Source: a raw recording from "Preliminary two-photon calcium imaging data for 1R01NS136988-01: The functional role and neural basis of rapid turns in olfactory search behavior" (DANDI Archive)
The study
In the Drosophila central complex, GLNO neurons relay self-motion information through the paired noduli to the EPG compass neurons, which track heading. The authors image left and right GLNO neurons in tethered flying flies during mechanical or visual stimulation simulating rotation at different speeds, to study how mechanosensation helps estimate self-rotation during rapid flight turns (saccades).

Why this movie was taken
It is one of many sessions from several flies; this one is a mechanosensory session in a 3-day-old female (sub-11; UAS-GCaMP7f; UAS-tdTomato x R76E11-Gal4). The two noduli lie one above the other; which is the fly's left is not stated. Left panel: GCaMP7f, brighter with calcium. Right panel: tdTomato, an activity-independent reference, same field; the file's channel labels appear swapped, so channels were assigned from their dynamics. The clip is an excerpt (raw frames 1020-1961 of 2275), 6 raw frames averaged per frame, about 0.38 s apart, 0 to 59.67 s. Background subtracted, smoothed, fixed contrast per panel; motion and bleaching not corrected. Stimulus times, wing movements and scale are not available. It was not chosen for its content and may be uneventful.

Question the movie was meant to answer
How, if at all, does GLNO calcium signal in each nodulus vary over time during flight with mechanosensory stimulation, judged against the tdTomato reference?

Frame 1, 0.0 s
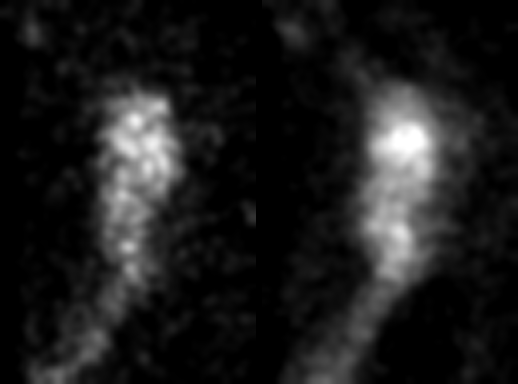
The GLNO neurons fill part of each of the two noduli with their axon terminals, stacked here one above the other and merging at their border, and a neurite bundle trails away from the lower nodulus. In other work, each GLNO cell collects input in the lateral accessory lobe and gall and sends its axon to the dorsal unit (NO1) of the nodulus on the same side (PMC6283239), where it contacts PEN neurons (PMC9477501). PEN cells shift the EPG heading bump as the fly turns (PMC5440168), so the difference between left and right GLNO activity could tell the compass which way, and how fast, the animal is rotating. The experiment asks whether mechanosensory stimulation during flight changes calcium in these terminals, together or in opposite directions.

At this moment GCaMP7f is bright in both noduli, about one and a half times brighter in the upper. tdTomato is about a quarter brighter there too, so roughly half of the difference probably reflects how much labelled terminal lies in the optical plane; the rest may be higher calcium. The fine GCaMP7f speckle is mostly photon noise and should not be read as active boutons. A single frame sets no resting level, and we do not know whether a stimulus is on, so the informative signal will be GCaMP7f changes in one nodulus that tdTomato does not share.

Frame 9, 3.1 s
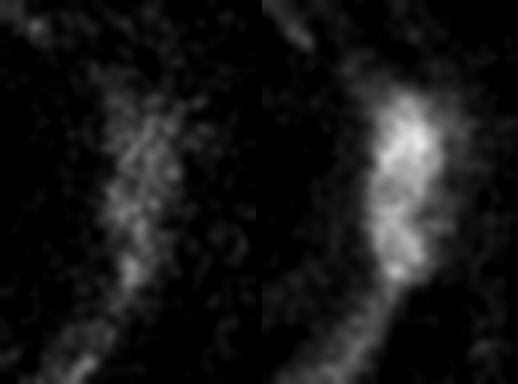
Calcium falls in the GLNO terminals of both noduli together. GCaMP7f is strong on both sides at 1.9 s, clearly weaker by 2.7 s and at less than half its earlier level by 3.1 s. tdTomato loses under a fifth of its brightness over the same time, partly from its peak in the upper nodulus, so movement or a focus shift cannot easily explain a drop this large. A drop over about a second fits reduced GLNO firing, with calcium being cleared and GCaMP7f unbinding. The shared fall probably reflects a drive common to both sides, such as stimulus or flight state, rather than a turn signal, but neither is recorded here.

Before this, the balance shifted briefly, toward the lower nodulus at 0.4 s and the upper at 1.1 s, while both sides stayed fairly active. Those could be alternating left-right activity on top of a shared level, but each lasts only a frame or two.

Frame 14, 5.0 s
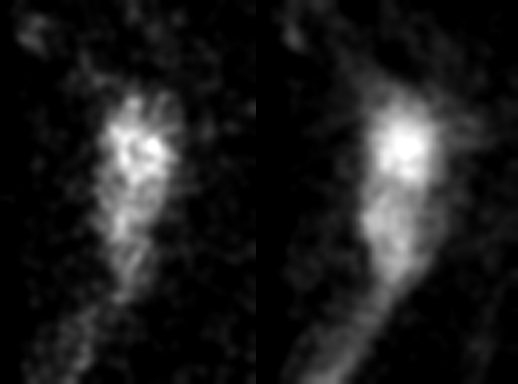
Calcium rises in the GLNO terminals of one nodulus before the other, the first clear left-right difference that lasts more than one frame. Both noduli stay low until 3.8 s. By 4.2 s GCaMP7f has jumped in the upper nodulus alone, and it remains high there at 4.6 s while the lower nodulus stays near its trough. By 5.0 s the lower one has risen too, though less.

tdTomato also brightens in the upper nodulus, so a focus shift or some GCaMP7f bleed-through may inflate that rise. But tdTomato had already recovered there by 3.8 s with little GCaMP7f gain, and it barely changes in the lower nodulus at 5.0 s, so most of both rises is probably calcium.

The abrupt onset fits a burst of firing in one side's GLNO cells, perhaps driven by a simulated or attempted turn. The later rise could be a reversal or a shared drive joining in; without stimulus or wing records, these cannot be separated.

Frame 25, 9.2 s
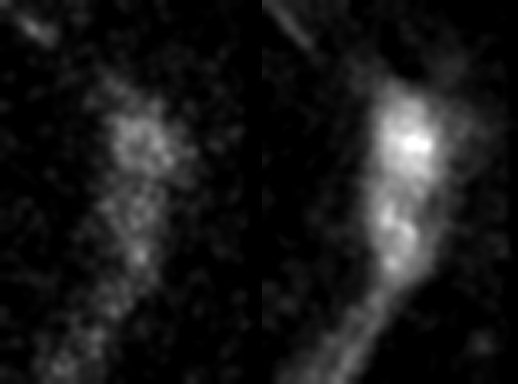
GLNO activity switches sides briefly, then the upper side regains the lead as both subside. At 5.7 s calcium is still high in the upper nodulus, while the lower has slipped back, so its rise at 5.0 s was not the start of a sustained reversal. By 6.5 s GCaMP7f is strong in the lower nodulus and has dropped in the upper. The lower peaks around 6.9 s as the upper recovers, and the upper is slightly ahead by 7.3 s. The lower then falls away first: the upper leads clearly at 8.0 and 8.8 s, and at 9.2 s it is reduced but still above its trough at 3.1 s, while the lower is low.

tdTomato follows each swing by a small amount, dimming in the upper nodulus and brightening slightly in the lower. That pairing looks more like a little GCaMP7f light leaking into the tdTomato channel than movement. tdTomato stays bright through the later decline, so the decline is calcium.

A narrow strand of the neurite bundle also lights up at 6.5 to 7.6 s, suggesting that axons supplying the lower nodulus were firing, not just their terminals. Opposite changes fit a reversal in turn direction, which makes alternation at 0.4 and 1.1 s more plausible. The overlap near 7 s could be shared drive, or calcium from one side not yet cleared as the other fires.

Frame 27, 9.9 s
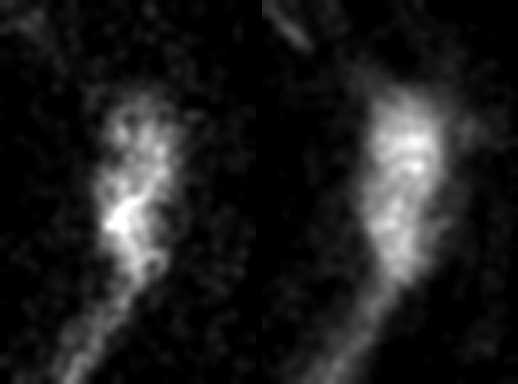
GLNO cells supplying the lower nodulus fire again, ending its lull within about 0.7 s. At 9.6 s GCaMP7f rises moderately through the lower nodulus, with a hot spot at one edge. By 9.9 s that spot has become an intense branched path, continuous with a bright strand in the neurite bundle, and the nodulus as a whole is about two and a half times brighter than at 9.2 s. The upper nodulus, already somewhat raised, gains much less.

tdTomato changes by only about 15% in the lower nodulus, shows no matching branch, and is no brighter in the bundle. Its upper peak dims and its texture shifts, so the tissue may have moved slightly, but movement alone cannot explain this rise. The bright path probably marks main axon branches with calcium entering along them, although a small focus shift could sharpen their outline.

This repeats the pairing of lower-nodulus and bundle activity seen at 6.5 to 7.6 s, strengthening the idea that the lit axons supply that side. It fits renewed drive favouring one turn direction, but the smaller upper gain leaves room for a shared component.

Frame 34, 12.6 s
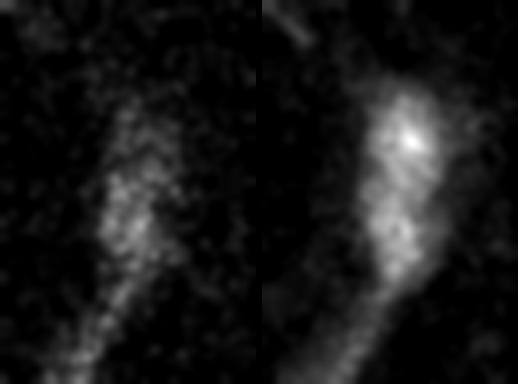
GLNO activity swaps sides twice, lower to upper and back, before the upper side goes quiet and the lower eases. The lower nodulus loses its bright branches by 10.3 s as calcium rises in the upper, which clearly dominates at 10.7 s. By 11.5 s the sides are close to even. At 11.9 s the lower nodulus leads while the upper has faded, and it too weakens through 12.2 s, but at 12.6 s it still holds about twice the upper's signal.

tdTomato keeps its overall brightness in both noduli, with only small shifts in its upper peak, so the swaps are mostly calcium. Opposite changes this quick fit turn drive reversing direction, perhaps a simulated rotation or attempted turns, and strengthen the case for left-right alternation. The bundle dims while the upper nodulus leads and regains a bright strand as the lower takes over, again tying those axons to the lower side.

Here the decline arrives in sequence, upper first, so it need not reflect one shared drive ending; slow calcium clearance and GCaMP7f decay could also make separate responses overlap.

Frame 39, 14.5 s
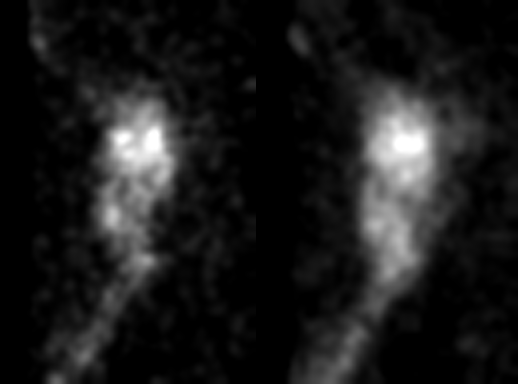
GLNO activity keeps alternating between the sides, weakly at first and then strongly. As the lower side finishes its decline from 12.6 s, calcium rises modestly in the upper nodulus at 13.0 s, and that side still leads at 13.4 s. The two are nearly even by 13.8 s. At 14.2 s GCaMP7f is strong throughout the lower nodulus and low in the upper. By 14.5 s the upper has tripled and jumped well above it, while the lower remains moderately active.

tdTomato hardly changes through the swing to the lower nodulus, so that swing is probably calcium. At 14.5 s tdTomato's upper peak brightens by under a fifth, about what a small leak of GCaMP7f light into that channel would give, so the much larger GCaMP7f jump is mostly calcium too.

So rapid a reversal fits turn drive switching direction, whether from the stimulus or the fly's own turns. The lower side's remaining signal could be uncleared calcium or a shared component. The bundle strand brightens toward the lower nodulus at 13.8 to 14.2 s, again linking those axons to that side.

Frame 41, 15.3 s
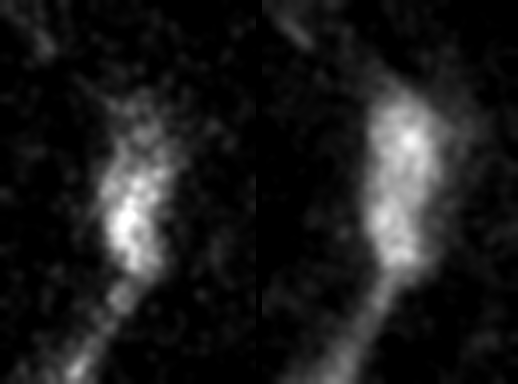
GLNO activity swings back to the lower nodulus, giving a full lower-upper-lower cycle in about 1.1 s since 14.2 s. At 14.9 s calcium in the upper nodulus is already falling from its peak but still leads, while the lower stays moderate. By 15.3 s GCaMP7f is strong through the lower nodulus and weak in most of the upper.

tdTomato dims slightly in the upper nodulus and brightens slightly in the lower, by amounts that fit GCaMP7f light leaking into that channel. It remains substantial in both noduli, without the strong lower bias seen in GCaMP7f, so the reversal is mostly calcium.

The staggered timing suggests that firing on the upper side eased before the lower side's burst, with the remaining upper signal decaying as calcium was cleared. That fits turn drive changing direction, though stimulus and self-generated turns remain inseparable. The bundle strand is already bright in its distant part at 14.9 s, before the lower nodulus takes over, but tdTomato brightens there too, so that lead is uncertain.

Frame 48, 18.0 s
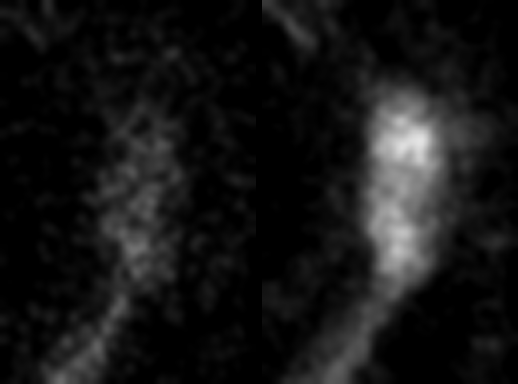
GLNO activity stays on the lower nodulus's side in two surges instead of swinging back, then subsides. Calcium there eases at 15.7 s, surges again into bright patches by 16.1 s and is still high at 16.8 s. It falls sharply by 17.2 s, then further to a shared low at 18.0 s. tdTomato persists in both noduli with only modest shifts, so lost focus cannot explain either the one-sidedness or the decline.

The repeated surge suggests renewed firing on one side, perhaps from sustained or repeated drive for the same turn direction. The decline fits firing stopping, followed by calcium clearance and GCaMP7f decay.

The upper nodulus sinks slowly to one of its lowest levels by 16.8 s and stays there through 18.0 s, although the lower has faded. Its GLNO cells could have been suppressed while the other side fired, but the lack of a rebound means that simple loss of drive and calcium clearance would look the same. The bundle is bright through 16.8 s and then dims with the lower nodulus, supporting their link.

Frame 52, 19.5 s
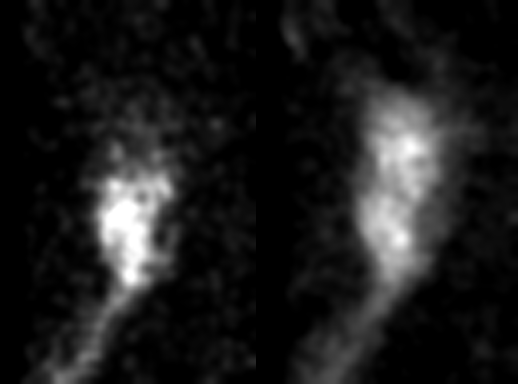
GLNO activity returns first on the upper side, weakly, then swings to a strong burst on the lower side. From the shared low, calcium builds over about 0.8 s in the upper nodulus and leads there at 18.7 s. By 19.1 s the lower nodulus has overtaken it, and at 19.5 s GCaMP7f is intense through most of the lower nodulus while the upper has faded.

tdTomato's upper peak brightens at 18.7 s and dims by 19.5 s as the lower nodulus brightens. These small changes follow GCaMP7f in each nodulus, as a slight leak between channels would, so both phases must be mostly calcium.

The weak-then-strong sequence resembles 13.0 to 14.2 s and fits turn drive reversing direction. The upper nodulus falls only to slightly above its level at 18.0 s, so loss of drive and calcium clearance would suffice, without active suppression. The bundle dims while the upper side leads, then regains a bright strand with the lower burst, again tying those axons to that side.

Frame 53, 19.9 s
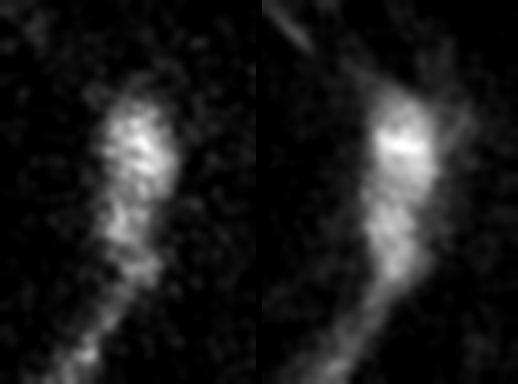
GLNO activity reverses again within one frame, from the strong lower-side burst at 19.5 s to upper-side dominance at 19.9 s. GCaMP7f rises from near its trough to a high level across the upper nodulus, while the lower falls by nearly half, losing its intense patches but keeping a moderate signal.

tdTomato's upper peak brightens and the lower nodulus dims slightly, each in the direction and about the amount expected if a little GCaMP7f light leaks into that channel. The tissue shifts only slightly, so the swap must be largely calcium. So steep a lower-side fall suggests that firing stopped abruptly, with the remainder being calcium not yet cleared or a weaker shared drive. This again fits turn drive switching direction, imposed or self-generated.

The bundle does not dim with the lower nodulus this time, and its distant part stays bright. Lingering axonal calcium could explain that, but tdTomato brightens there as well, so this frame neither supports nor clearly weakens the bundle's link to the lower side.

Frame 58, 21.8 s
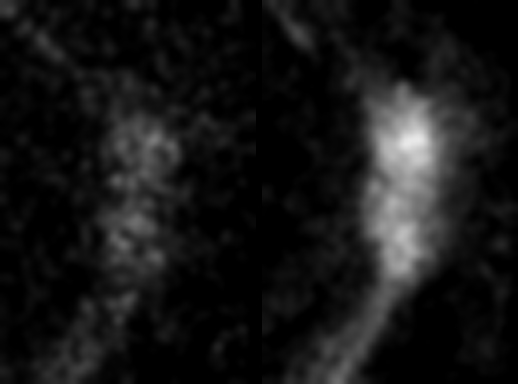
GLNO activity holds on the upper side instead of swinging back, then subsides in both noduli. Calcium in the upper nodulus stays high from 19.9 to 21.0 s, with intense patches at 20.3 to 20.7 s, weakens by 21.4 s and is low at 21.8 s. tdTomato stays bright in both noduli with only small texture shifts, so lost focus cannot explain the decline.

The lower nodulus, still moderate at 19.9 s, fades while the upper stays high. That favours uncleared calcium over a shared drive as the source of its remaining signal. The episode mirrors the sustained lower-side activity up to 16.8 s, so either side can hold the lead for a second or more, perhaps during a longer turn drive.

The bundle weakens over the same period and is faintest around 21.4 s, again matching the lower side. A thin process approaching the upper nodulus from the opposite end brightens in GCaMP7f from 20.3 to 21.4 s and is fading at 21.8 s, rising and falling slightly after the upper nodulus. It probably carries upper-side axons, mirroring the bundle on the lower side.

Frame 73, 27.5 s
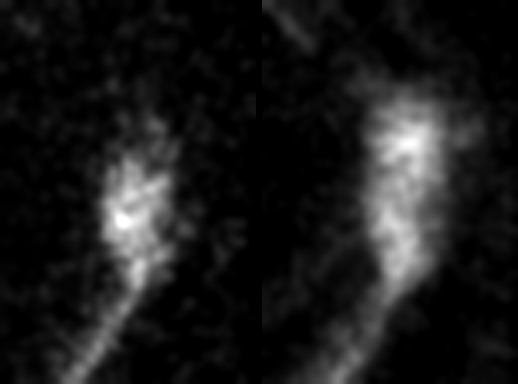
GLNO activity shifts to the lower side and stays biased that way far longer than in any earlier episode. From the shared low at 21.8 s, calcium rises in the lower nodulus from 22.6 s and leads by about two to four times from 23.0 to 26.0 s. The lead lapses at 26.4 s, when the lower falls to the upper's level, then returns by 26.8 s, and GCaMP7f surges to its strongest level of this stretch at 27.5 s. The upper side never fires strongly in between.

tdTomato stays bright in both noduli with no matching lower bias, so this is mostly calcium. A lead this long fits sustained or repeated drive for one turn direction, perhaps a longer simulated rotation or a persistent turning attempt, with the lapse and final surge suggesting that firing stopped and was renewed.

The upper nodulus is faintly brighter at 26.4 and 26.8 s, when the lower is weaker, and darker on either side. That hints at suppression by opposing drive, but the change is small. The bundle strand is brightest at 27.5 s while tdTomato there hardly brightens, strengthening its link to the lower side.

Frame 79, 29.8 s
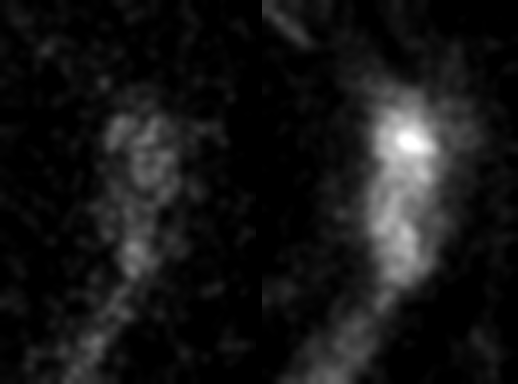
GLNO activity on the lower side winds down, ending its long lead, and the two noduli settle at a similar low level. Calcium in the lower nodulus is still intense at 27.9 s, then falls stepwise through 28.3 and 28.7 s and is low by 29.1 s. tdTomato stays bright there with no comparable loss, so this is a calcium decline. A fall spread over more than a second fits firing that stops or tapers, plus calcium clearance and GCaMP7f decay.

As the lower side fades, the upper nodulus brightens slightly from about 28.7 s, and by 29.8 s it is marginally ahead. This faint gain now lasts several frames, modestly strengthening the suggestion that the upper side is held below its resting level while the other fires. Weak new drive would look the same, and tdTomato's sharper upper peak at 29.8 s could exaggerate the final lead.

The bundle strand dims more slowly than the lower nodulus, remaining visible at 29.5 s, perhaps because calcium clears more slowly in those axons.

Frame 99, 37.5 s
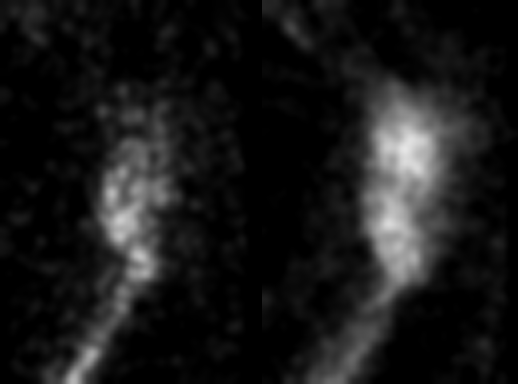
GLNO activity returns to the lower side in two separate episodes, so the low at 29.8 s looks like a pause in the lower-side bias rather than its end. Calcium in the lower nodulus is strong at 31.0 s, peaks at 31.7 s and declines unevenly to a low at 34.4 to 34.8 s. It then climbs over about two seconds to a second peak at 36.7 to 37.1 s and is still raised at 37.5 s. tdTomato stays bright in both noduli with only modest shifts, so these are mostly calcium changes.

The upper nodulus shows no strong response anywhere in this stretch, only a small lead at 30.2 s during the pause. Successive frames leave no room for a strong reversal like the earlier ones, so this is repeated activity on one side rather than alternation, perhaps repeated drive for one turn direction. The upper side is at its faintest around both lower peaks (31.7 and 37.1 s) and slightly brighter when the lower dips (32.5 s) or pauses (30.2 s), which adds a little to the case for suppression, though it is only moderately brighter at the 34.8 s low.

The bundle is faintest around 35.2 s and bright from 36.7 to 37.5 s, again following the lower nodulus.

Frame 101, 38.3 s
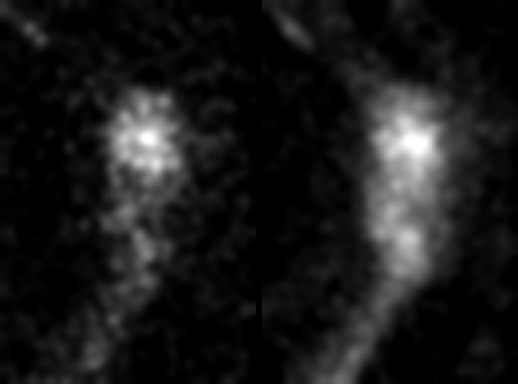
GLNO activity flips from the lower to the upper side in a single 0.4 s step and holds there, the first strong upper-side response seen since the one that faded by 21.8 s. Calcium in the upper nodulus jumps from near its trough at 37.5 s to a high level at 37.9 s and stays there at 38.3 s, while the lower nodulus loses its bright patches at once and then fades a little further.

tdTomato's upper peak also brightens, but only by about a tenth, close to what leaked GCaMP7f light would add, against a rise of about two and a half times in GCaMP7f. This fits turn drive reversing direction, with the lower side's remainder being calcium still clearing. The upper side evidently stayed responsive through the long lower-side bias.

The bundle dims with the lower nodulus, again matching that side. The thin process at the opposite end brightens in GCaMP7f at 38.3 s, one frame after the upper nodulus, as after 19.9 s. That supports it as an upper-side axon path, although tdTomato is sharper there too.

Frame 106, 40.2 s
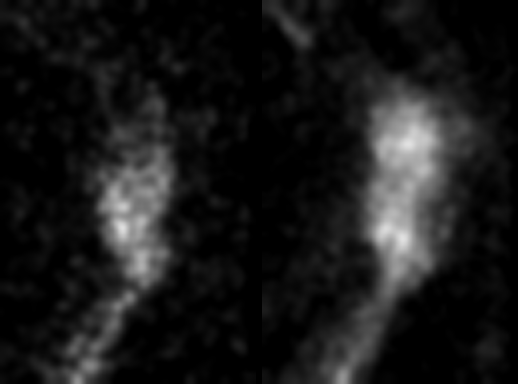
GLNO activity returns to the lower side, so the upper-side burst was a brief interruption, about a second long, of the lower-side bias. Calcium in the upper nodulus drops sharply by 38.6 s, though that side still leads while the lower stays weak. By 39.0 s the lower nodulus has taken over, and it holds a moderate lead through 40.2 s, with a slight dip at 39.8 s.

tdTomato's upper peak stays bright through 39.0 s, so the upper fall is a calcium decline. tdTomato brightens in part of the lower nodulus at 40.2 s, which may inflate only the latest gain. The order suggests upper-side firing eased before lower-side firing resumed, as turn drive reversed; the upper remnant then fades gradually, which clearance alone could explain.

The bundle brightens with the lower nodulus, again matching that side. The thin process at the opposite end fades in GCaMP7f but persists in tdTomato, modestly strengthening its link to the upper side.

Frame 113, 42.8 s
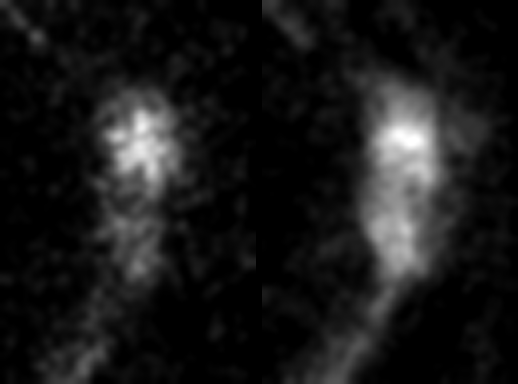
GLNO activity surges on the lower side, tapers, then hands over to a strong upper-side burst. Calcium in the lower nodulus reaches intense patches at 40.5 s and stays high through 41.3 s without matching tdTomato brightening, so the gain at 40.2 s probably began a real surge. The lower side has weakened by 42.1 s, the noduli are nearly even at 42.5 s, and by 42.8 s the upper clearly dominates.

tdTomato's upper peak is already brighter at 42.5 s, when GCaMP7f there is only moderate, so the final jump is mostly calcium. Unlike the abrupt flip by 37.9 s, lower-side firing seems to have eased before the upper burst. This fits turn drive fading and then reversing; the weak upper rise between could be release from suppression or early new drive.

The bundle dims with the lower nodulus. The thin process at the opposite end lights up in GCaMP7f at 42.8 s without brightening in tdTomato, the best support yet that it carries upper-side axons.

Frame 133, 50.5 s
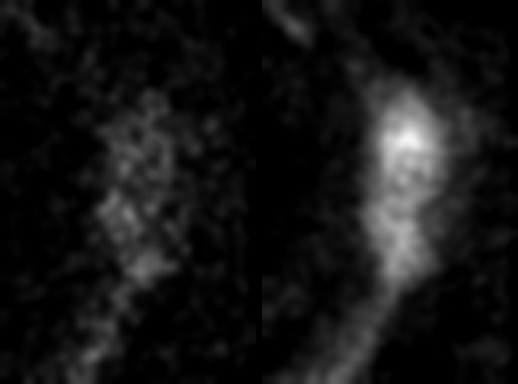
GLNO activity on the two sides overlaps twice, and then the upper side fires alone. After its burst at 42.8 s the upper nodulus stays high while the lower rises to match it at 43.6 s. They are close to even again at 44.4 to 44.8 s, and both decline, the lower last, to a low at 45.9 s. Both then start up together at 46.3 s and are strong and nearly even at 46.7 s and again at 47.4 s. The upper drops faster, leaving the lower slightly ahead at 47.8 s. At 48.6 s calcium jumps in the upper nodulus alone, and that side holds about twice the lower's level until 49.3 s before both are low by 50.1 to 50.5 s.

tdTomato's upper peak brightens at 46.7 s more than channel leak would explain, so a focus shift may slightly inflate the rise there, but the lower nodulus shows no such excess, so the joint rise is mostly calcium. Because both sides rise in the same 0.4 s step, it could reflect drive unrelated to turn direction, such as a change in flight state or mechanosensory input to both sides. Alternation faster than the frame time, blurred by GCaMP7f decay, remains possible. The upper burst that follows fits turn drive in one direction again.

The bundle is bright at 43.6 s and 46.7 s, when the lower side is active, and dim during the upper burst. The thin process stays visible in GCaMP7f from 43.6 to 45.5 s and is clear again by 49.0 to 49.3 s, trailing upper-side activity, though it is faint at 46.7 s itself.

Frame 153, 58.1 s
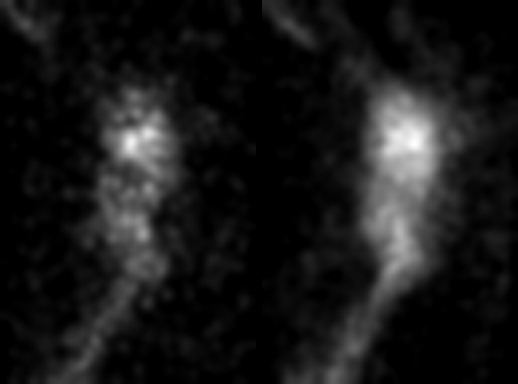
GLNO activity alternates between one-sided bursts, five in about six seconds. Calcium stays low through 51.6 s, then jumps in the upper nodulus alone at 52.0 s. The lower takes over by 52.8 s, peaks at 53.6 s and has partly eased by 54.3 s. The upper dominates from 55.1 s, peaking as the lower falls to its low, and fades. From 57.0 s the lower rises again and clearly dominates at 57.4 and 57.8 s, and by 58.1 s the upper has jumped back above it.

tdTomato changes by less than a tenth during the lower surge at 53.6 s, so that is mostly calcium. Its upper peak brightens modestly with each upper burst, mostly as expected from a slight leak of GCaMP7f light, while GCaMP7f changes two- to fourfold. The sequence fits turn drive reversing direction again and again. The moderate lower signal at 58.1 s is what remains of the burst at 57.8 s, so it needs no shared drive.

The bundle is bright with the lower surges and dim with the upper bursts at 52.0 and 55.5 s, again matching the lower side. The thin process is faint at the lower peaks of 53.9 and 57.8 s and clearer through 55.1 to 57.0 s and at 58.1 s, which favours its link to the upper side, although tdTomato varies there too.

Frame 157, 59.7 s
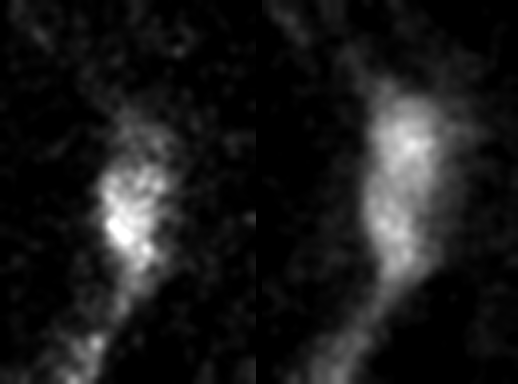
GLNO activity hands over from the upper to the lower side, and the clip ends on a strong lower-side burst. Calcium eases in both noduli by 58.5 s, with the upper still leading. As the lower recovers, the sides are close to even at 58.9 s; the lower leads by 59.3 s, and at 59.7 s GCaMP7f is intense there while the upper has faded.

tdTomato's upper peak dims and the lower nodulus brightens slightly, no more than a small leak of GCaMP7f light would produce, so the swap is mostly calcium. This gradual handover, unlike the flip by 37.9 s, fits turn drive fading before it reverses, whether imposed or self-generated.

The bundle brightens with the lower burst with little change in tdTomato, again matching that side. The thin process brightens and fades with tdTomato here, so this stretch alone says little; over the whole clip its GCaMP7f follows the upper nodulus, with a slight lag, and not the lower.

Overall, calcium mostly varies one side at a time, with both sides active together in about a quarter of the active frames; what drives it remains unrecorded.

